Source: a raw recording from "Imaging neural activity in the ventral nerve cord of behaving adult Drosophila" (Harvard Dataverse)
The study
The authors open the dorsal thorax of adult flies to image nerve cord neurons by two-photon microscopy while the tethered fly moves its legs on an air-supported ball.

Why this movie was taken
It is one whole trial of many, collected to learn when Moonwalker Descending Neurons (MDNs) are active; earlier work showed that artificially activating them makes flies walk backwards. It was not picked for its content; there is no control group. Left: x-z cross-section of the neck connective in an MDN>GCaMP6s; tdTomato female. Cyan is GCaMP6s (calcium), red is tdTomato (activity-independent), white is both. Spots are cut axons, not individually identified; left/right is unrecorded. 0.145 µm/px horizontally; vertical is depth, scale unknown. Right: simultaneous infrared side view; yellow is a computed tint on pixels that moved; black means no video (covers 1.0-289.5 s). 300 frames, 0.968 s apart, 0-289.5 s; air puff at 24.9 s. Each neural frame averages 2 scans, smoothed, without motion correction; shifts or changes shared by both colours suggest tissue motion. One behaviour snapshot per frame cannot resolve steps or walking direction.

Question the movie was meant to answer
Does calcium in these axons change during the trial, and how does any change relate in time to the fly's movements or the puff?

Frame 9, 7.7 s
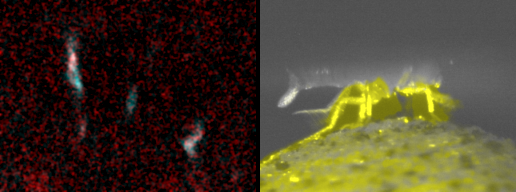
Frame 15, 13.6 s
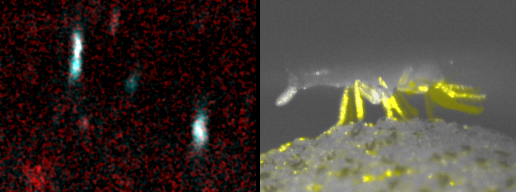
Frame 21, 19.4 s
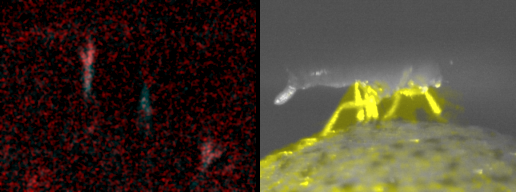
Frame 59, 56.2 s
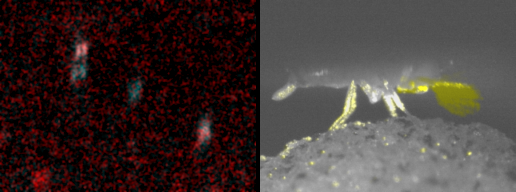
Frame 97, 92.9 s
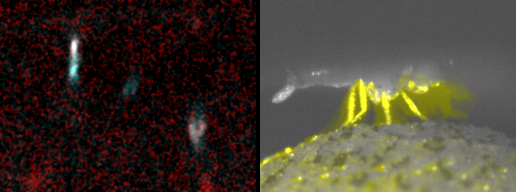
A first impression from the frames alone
Many MDN calcium episodes run up to a stop, so the neurons may help end walking as well as reverse it. Seen: the outer axons are GCaMP6s-rich just before or at several stops. Examples are 13.6 s, 49-52 s before the stop at 53.2 s, 100.7 s before the stop at 102-103 s, 145-147 s, 209.1 s before the pause at 210 s, 246-247 s, 260.5-263.4 s and 280.8-282.7 s before the stop by 284.7 s. Calcium often rises late in a bout and then falls during the standing, probably grooming, phase. GCaMP6s lags firing, so the firing would precede the stop. Counterexamples: the stop at 177.2 s and the later stand near 187.8 s had no burst, and the episodes ending near 119 s and 168 s did not end in a stop. Other work: MDNs connect to neurons that halt forward walking, so a role in braking is plausible. The notes treat high calcium at stops only as leftover from walking.

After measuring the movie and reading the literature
Moonwalker calcium falls in grooming, not before stops
The calcium rise that one reader saw before stops in one recording did not repeat in the same fly's other recording and was not shown in a second fly; what did hold, in that one fly, is that calcium in these backward-walking neurons fell in 15 of 16 pauses with sweeping forelegs but not regularly in motionless pauses.

The test that the proposal most needs came out against it. If moonwalker descending neurons help end walking, calcium before stops should exceed that at the same bout age in walking that continues. It does so in 15 of 28 stops over four trials (p=0.53), and in the main trial alone in 7 of 9 (p=0.12). Walking direction and silencing, the other tests needed, cannot be done here.

The reader did see something real. In the main trial the pre-stop ratio exceeds random mid-bout times (log +0.26 versus -0.05, p about 0.01), and 6 of 10 named times lie above the 93rd percentile. But the stops at 127.8 and 187.8 s have low calcium before them, and the trial of the same fly eleven minutes earlier shows no excess in 16 stops (p=0.37). A second fly has too few stops to decide.

What holds better, in one fly, is a difference between kinds of stand. When fly 3 stops and sweeps its forelegs, probably grooming, the ratio ends lower in 15 of 16 stands, against 3 of 7 motionless stands. The effect survives adjusting for entry level and duration (p=0.02), and is seen in each axon, without clipped pixels and at every threshold tried. Averaging two scans and tissue motion blur the spots but should not lower a box-summed ratio selectively; fly 3 lacks a usable control spot. The contrast was chosen after seeing the data, and one grooming stand rose. I infer that these neurons quieten in grooming, which leaves an apparent peak at the stop. Backward steps, the source paper's finding, may supply the peak itself.

Some motionless stands are calcium-rich. At 114.1 and 197.9 s in fly1_1315 the ratio climbs from about 0.8 to above 3, and in the second case it is still high 32 s later, with planted legs and a little-changed central spot. Leftover calcium cannot climb like that. Yet only 6 of 11 motionless stretches in fly 1 and 4 of 7 in fly 3 exceed the walking 75th percentile, and fly 3's motionless mean is ordinary. In fly1_1305 the raw green of the central spot also rises when still. Isometric pushing, drift and individual differences remain open.

The passages of the source that I opened do not align MDN activity to stops, grooming or rest. Pair1 work makes a halting route plausible; rest-encoding descending neurons exist but were not identified as MDN in what I read. My search of open papers was limited, so 'not found' is weak evidence of novelty. Shown: correlations in two flies, the grooming fall in one. Untested: any cause.

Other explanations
1. MDN braking, about 12% as a rule. For: main-trial excess; in fly 1 the rise begins about 0-2 s before the stops at 114.1 and 197.9 s, so with sensor lag firing at or before the stop is possible; Pair1, an MDN partner, can arrest adult walking. Against: 15 of 28 age-matched stops; bursts in walking without a stop; stops without a burst; entry level is low before some stops.
2. Backward steps just before stopping, about 35% as the source of the main-trial peaks; compatible with the best explanation. For: the paper's main MDN result. Against: does not explain high calcium lasting through immobility. Untested: direction is not resolved.
3. Leftover sensor decay: explains part of any fall after walking. Against as the full account: 4 of 7 motionless stands of the same fly do not fall, and fly 1's ratio rises into some stands.
4. Tissue motion, focus, clipping or two-scan averaging, about 7%. Grooming and walking move the tissue and averaging splits the spots; a ratio summed over a generous box should tolerate this. Against: effect in each axon and without clipped pixels; central-spot ratio of fly 1 is nearly flat (1.00 vs 1.00; 1.01 walking vs 0.91 still). For: central-spot raw green rises 36% when still in fly1_1305 (275 to 374); fly 3 has no usable ratio control.
5. Drift or declining preparation: fly 1 differences survive linear detrending, but the high fly1_1305 stands are both late, so not excluded.
6. Isometric pushing by still legs: not excluded by the side view.

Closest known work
Nearest: PMC6197219 (source, passages opened). Same: these neurons, this dataset, left-right coupling. Differs: firing before backward walking. Left as new: the fall in foreleg-grooming stands (1 fly) and high calcium in some motionless stands.
PMC9605690 (passages opened): rest-encoding and head-grooming descending neurons exist; MDN is not assigned to rest in the passages read.
PMC8298091 (passages opened): Pair1 activation arrests adult forward walking but not grooming-like movements; no MDN recording at spontaneous adult stops.
PMC6097840 (passages opened): larval MDN activates backward and inhibits forward crawling; larva.
PMC11446846 (passages opened): adult halt neurons; MDN is treated as a walk neuron, and BRK suppresses MDN-driven backward walking.
PMC7710706 (passages opened): MDN targets for hindleg stance and swing; no spontaneous stops seen.
PMC13001486 (passages opened): synchronous MDN firing starts backward walking; no stops or rest seen.
PMC6395010 (abstract only): brain activity rises globally in walking, not in grooming; a general-state account of the grooming fall.
PMC6135764 (abstract only): DNp09 and freezing; different neuron.

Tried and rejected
Braking as a rule: rejected by the same fly's other trial and by age matching. Significance from circular shifts alone in the main trial: not accepted, since a fall in grooming and climb in walking lifts late-bout values by itself. One common ball-calcium relation: rejected; weakly positive after movement in fly 3, about -0.65 near zero lag in fly1_1315. High calcium in all motionless stands: rejected, 10 of 18. Earlier count of 16 of 17 grooming falls included a stand already under way at the start of the file; corrected to 15 of 16. Fly 3 middle spot as ratio control: unusable, almost no tdTomato. Walking direction: not resolvable, not attempted.

